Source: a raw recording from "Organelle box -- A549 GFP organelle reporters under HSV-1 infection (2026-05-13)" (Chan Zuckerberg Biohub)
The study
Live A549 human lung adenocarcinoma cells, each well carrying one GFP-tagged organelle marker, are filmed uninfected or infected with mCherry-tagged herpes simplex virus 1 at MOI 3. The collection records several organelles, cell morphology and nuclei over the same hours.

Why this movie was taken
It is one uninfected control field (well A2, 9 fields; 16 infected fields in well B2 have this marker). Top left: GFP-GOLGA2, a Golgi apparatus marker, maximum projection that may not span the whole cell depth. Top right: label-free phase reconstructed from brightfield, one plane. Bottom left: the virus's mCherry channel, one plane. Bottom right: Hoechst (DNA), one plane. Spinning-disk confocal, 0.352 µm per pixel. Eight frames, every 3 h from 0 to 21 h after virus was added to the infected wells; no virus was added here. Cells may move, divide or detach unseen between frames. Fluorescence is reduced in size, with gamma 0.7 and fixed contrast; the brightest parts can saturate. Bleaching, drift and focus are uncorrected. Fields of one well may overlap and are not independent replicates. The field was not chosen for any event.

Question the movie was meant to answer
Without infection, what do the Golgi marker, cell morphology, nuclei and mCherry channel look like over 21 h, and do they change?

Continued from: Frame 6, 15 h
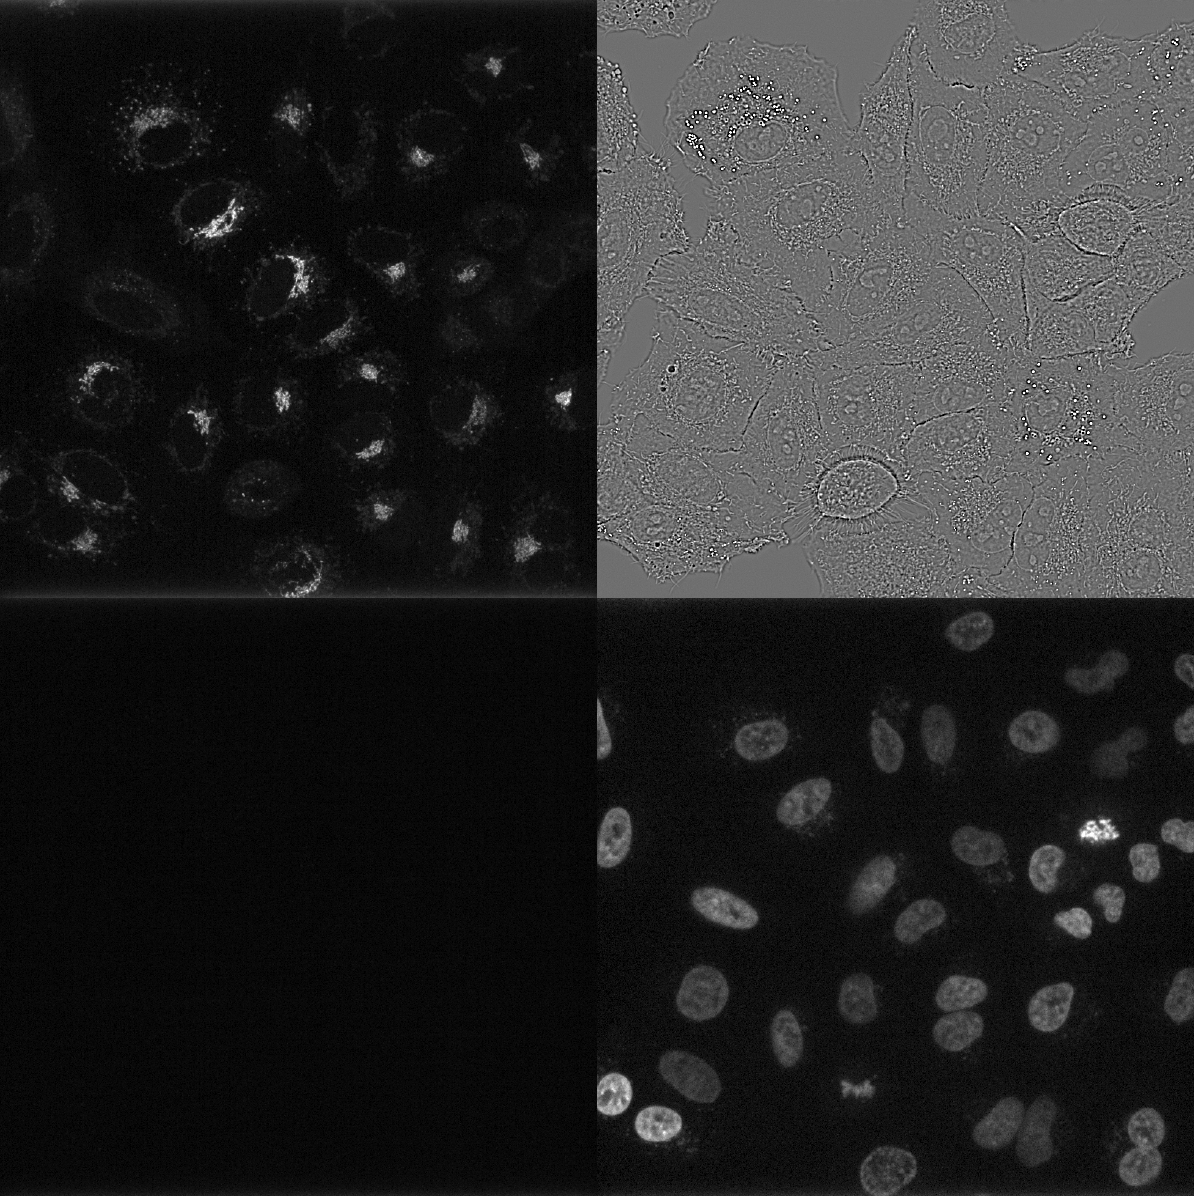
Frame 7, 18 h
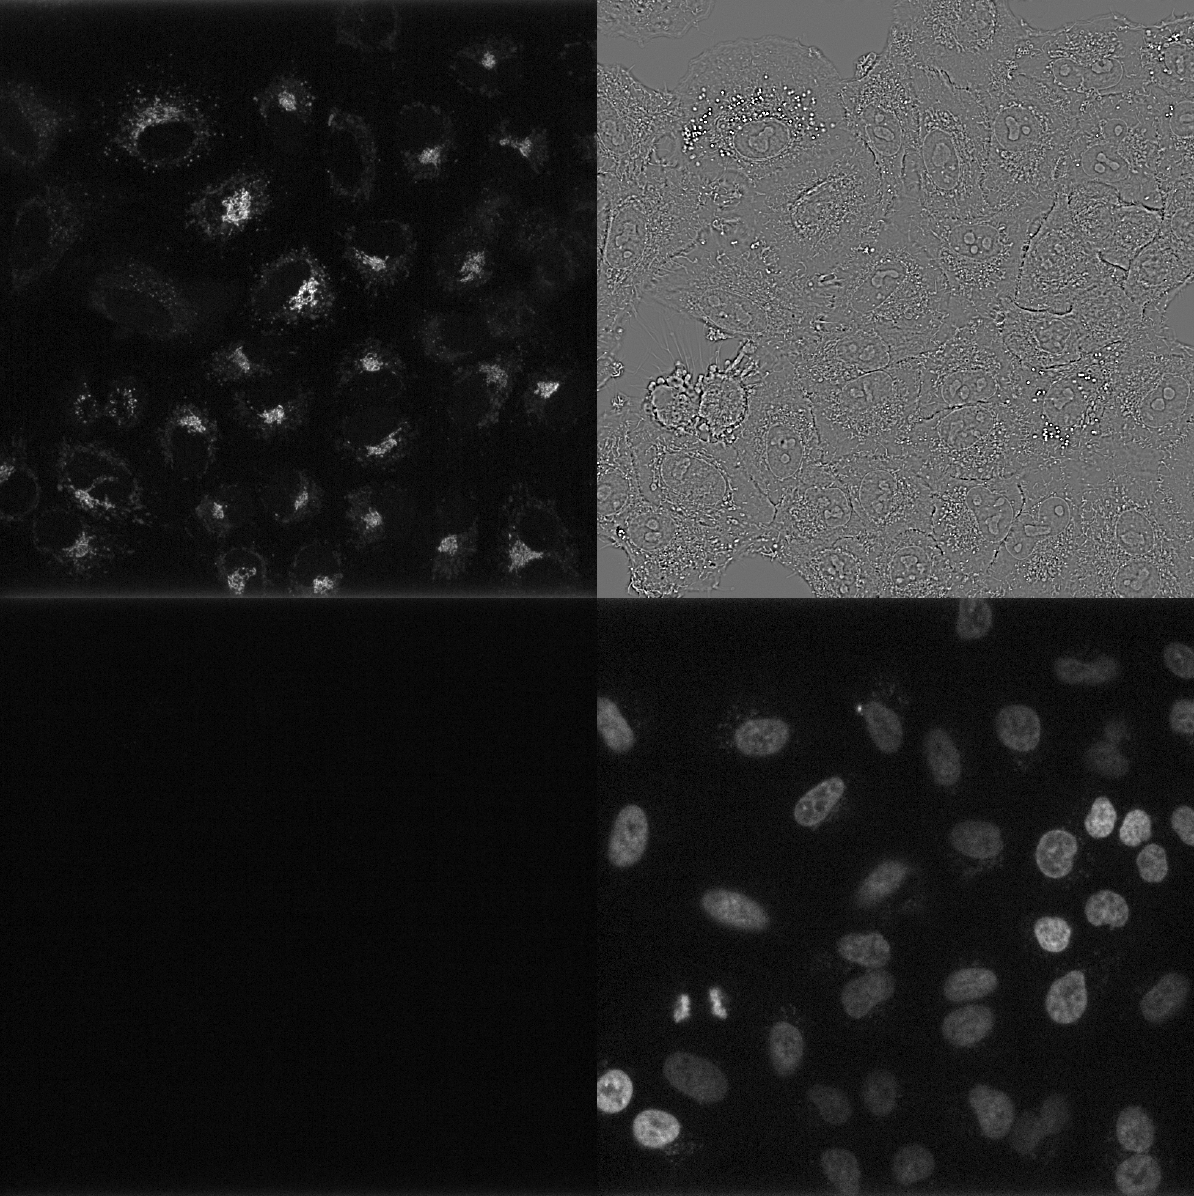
Reassembly and partitioning of the Golgi are now visible. The plate-stage cell at 15 h has left two flattened cells, each with a single nucleus and a compact GFP-GOLGA2 focus beside it, so a Golgi seen dispersed has regathered within 3 h.

In the lower left of the sheet, a cell with a large, round nucleus and loosened Golgi at 15 h is caught in late anaphase or telophase. Two condensed chromosome masses have separated, and the cell body is pinching into two blebbing halves. Each half holds distinct Golgi puncta, coarser than the mostly diffuse signal of the earlier plate-stage cell. They are probably inherited clusters starting to coalesce as CDK1 activity falls, before the chromosomes decondense.

The lower-edge cell with the opened ribbon has also become two cells with compact Golgi, favouring G2 unlinking. The bright condensed neighbour has divided too, and its daughters have flattened beside the earlier four. mCherry stays dark, so this whole cycle of dispersal and recovery occurs without virus.

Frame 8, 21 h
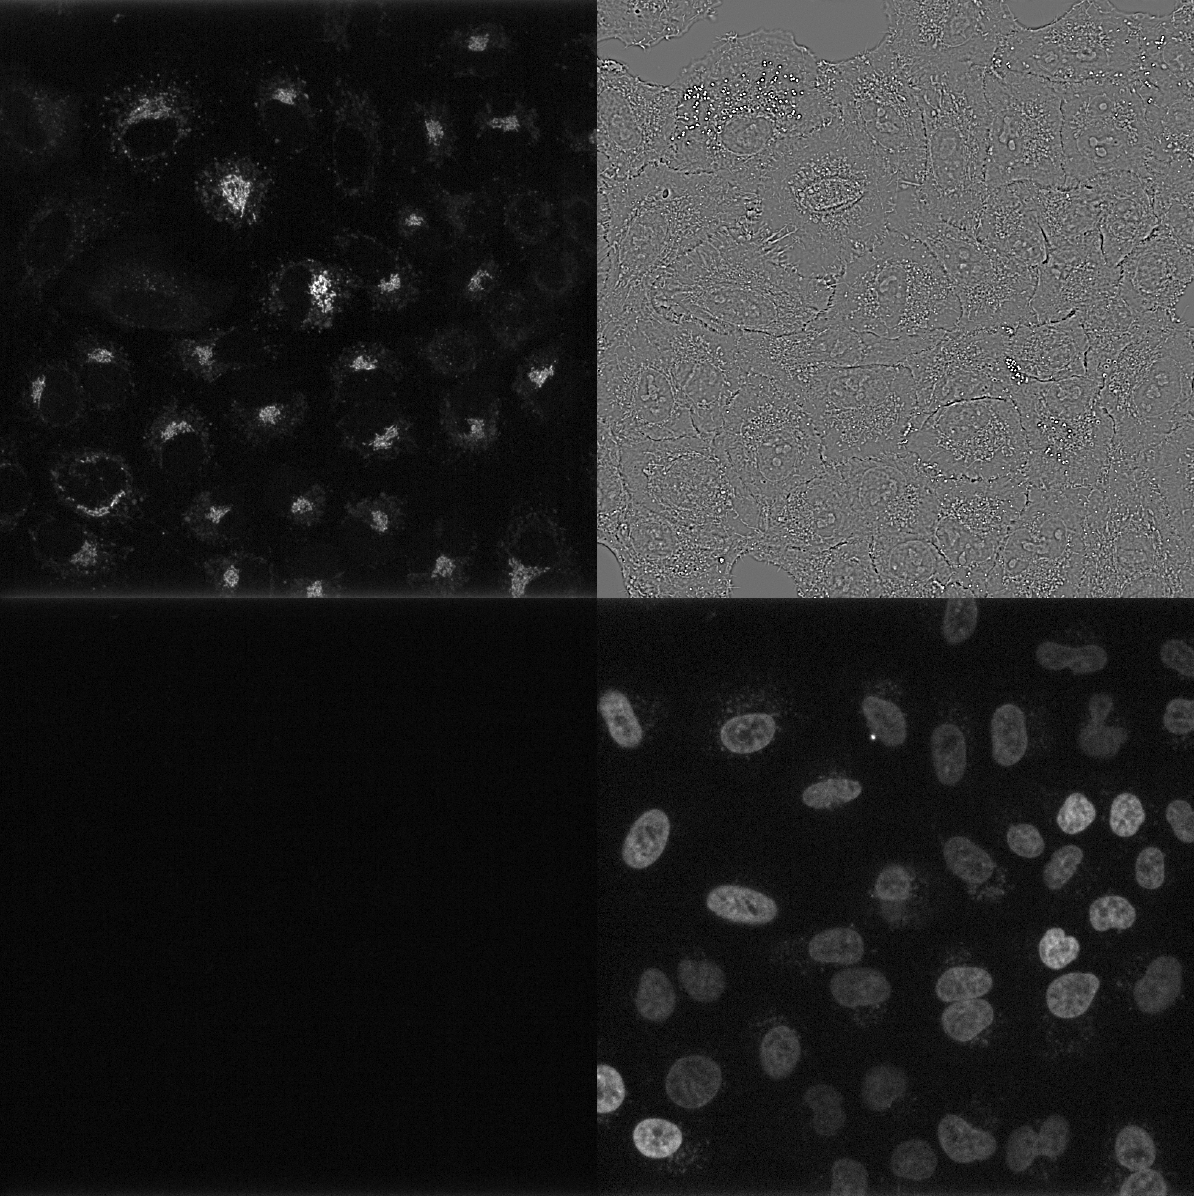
The anaphase–telophase cell has completed division: two decondensed nuclei now sit in separate, flattened cells, each with a compact GFP-GOLGA2 ribbon. The coarse puncta seen in each half at 18 h have therefore regathered within 3 h, probably as dynein clusters the fragments and they fuse. The sheet has also closed over the bare ground beside this pair.

Among the bright nuclei, another cell has apparently divided, leaving two smaller nuclei and two compact Golgi. It is the likeliest match for the cell flagged at 9 h, so that cell did divide, but only after 18 h. Its ribbon was juxtanuclear at 18 h, again showing that three-hour sampling can miss G2 unlinking.

Near the lower-left edge of the sheet, a nucleus has rounded while its Golgi has spread into a ring around the rim. This resembles the larger of the opened-Golgi cells that divided after 0 h, so G2 is plausible. The 9 h candidate, whose less complete rim arc closed again hours before division, warns against predicting when.

Over 21 h, this uninfected field shows continued proliferation and spreading. Its Golgi dispersal is transient and cell-specific, with no population-wide fragmentation. mCherry stays dark.

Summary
A549 cells keep the cis-Golgi, marked by GFP-GOLGA2, as a ribbon beside the nucleus. Other work shows that dynein gathers it and mitotic kinases disperse it. Here, each dispersal followed to its end was reversed.

At 0 h most labelled cells had compact ribbons, but two with large nuclei had opened theirs, one around the nuclear rim and one over and beside the nucleus. Both had divided by 3 h into daughters with compact Golgi. More divisions were inferred at 9 h. At 12 h two weakly labelled cells were caught rounded with condensed chromosomes. At 15 h a well-labelled mitotic cell had lost its ribbon to diffuse signal and puncta; by 18 h its daughters had compact Golgi. An anaphase–telophase cell with coarse puncta at 18 h had become two flattened cells with compact Golgi by 21 h. A cell flagged at 9 h for its rounder nucleus and Golgi along the rim probably divided only between 18 and 21 h.

Meanwhile the islands spread, met from 9 h and formed a nearly continuous sheet. A rounded, granular body holding two nuclei at 0 h flattened into that sheet by 12 h as its nuclei moved apart. About twelve divisions were seen or inferred, and nuclei in view rose from roughly 30 to over 40, though some cells crossed the field edges.

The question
Without infection, the population changed but kept its general organisation. Most labelled Golgi stayed juxtanuclear, with loosening, rim-spreading or dispersal in individual cells. Cells flattened, migrated, divided and closed gaps. Nuclei varied in shape, with clear mitotic figures at 12, 15 and 18 h. Hoechst fell by over a third in the first 3 h and drifted lower later, probably from bleaching or dye loss. mCherry stayed at its starting background throughout; an infected field shown at the same contrast lights up from 6 h, so this darkness is informative.

The movie answers clearly for this field; 0 and 21 h show the overall change, and 15–21 h the Golgi cycle. It answers only partly for uninfected cells generally: it is one field, sampled every 3 h, with uneven marker expression. By itself it cannot show what the virus does.

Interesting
1. The granule-rich cell kept a single nucleus and a loose, punctate Golgi from 0 to 21 h. It may be slow-cycling, senescent or alveolar type II-like. The persistence is clear; the cause is a guess. Lipid, lamellar-body and senescence stains with EdU would separate these, and such cells could be mistaken for infected ones.

2. Three neighbouring bright-nucleus cells with little GFP-GOLGA2 entered visible mitosis at 12 and 15 h. They may be a clone sharing cycle timing and weak reporter expression. The timing is clear, the kinship moderately likely; lineage tracking from plating and endogenous GM130 staining would test it.

3. The two nuclei left by the horseshoe-nucleus cell remained lobed or dumbbell-shaped at 12–21 h. Daughters may inherit a lamina or chromosome defect, or reshape under crowding. The daughters of the lower-edge cell, whose parent nucleus was a smooth oval, also became waisted, so an inherited defect is not required. I am moderately confident of the shapes, since one plane can hide overlapping nuclei. Confocal stacks with lamin staining and shorter intervals would test this.

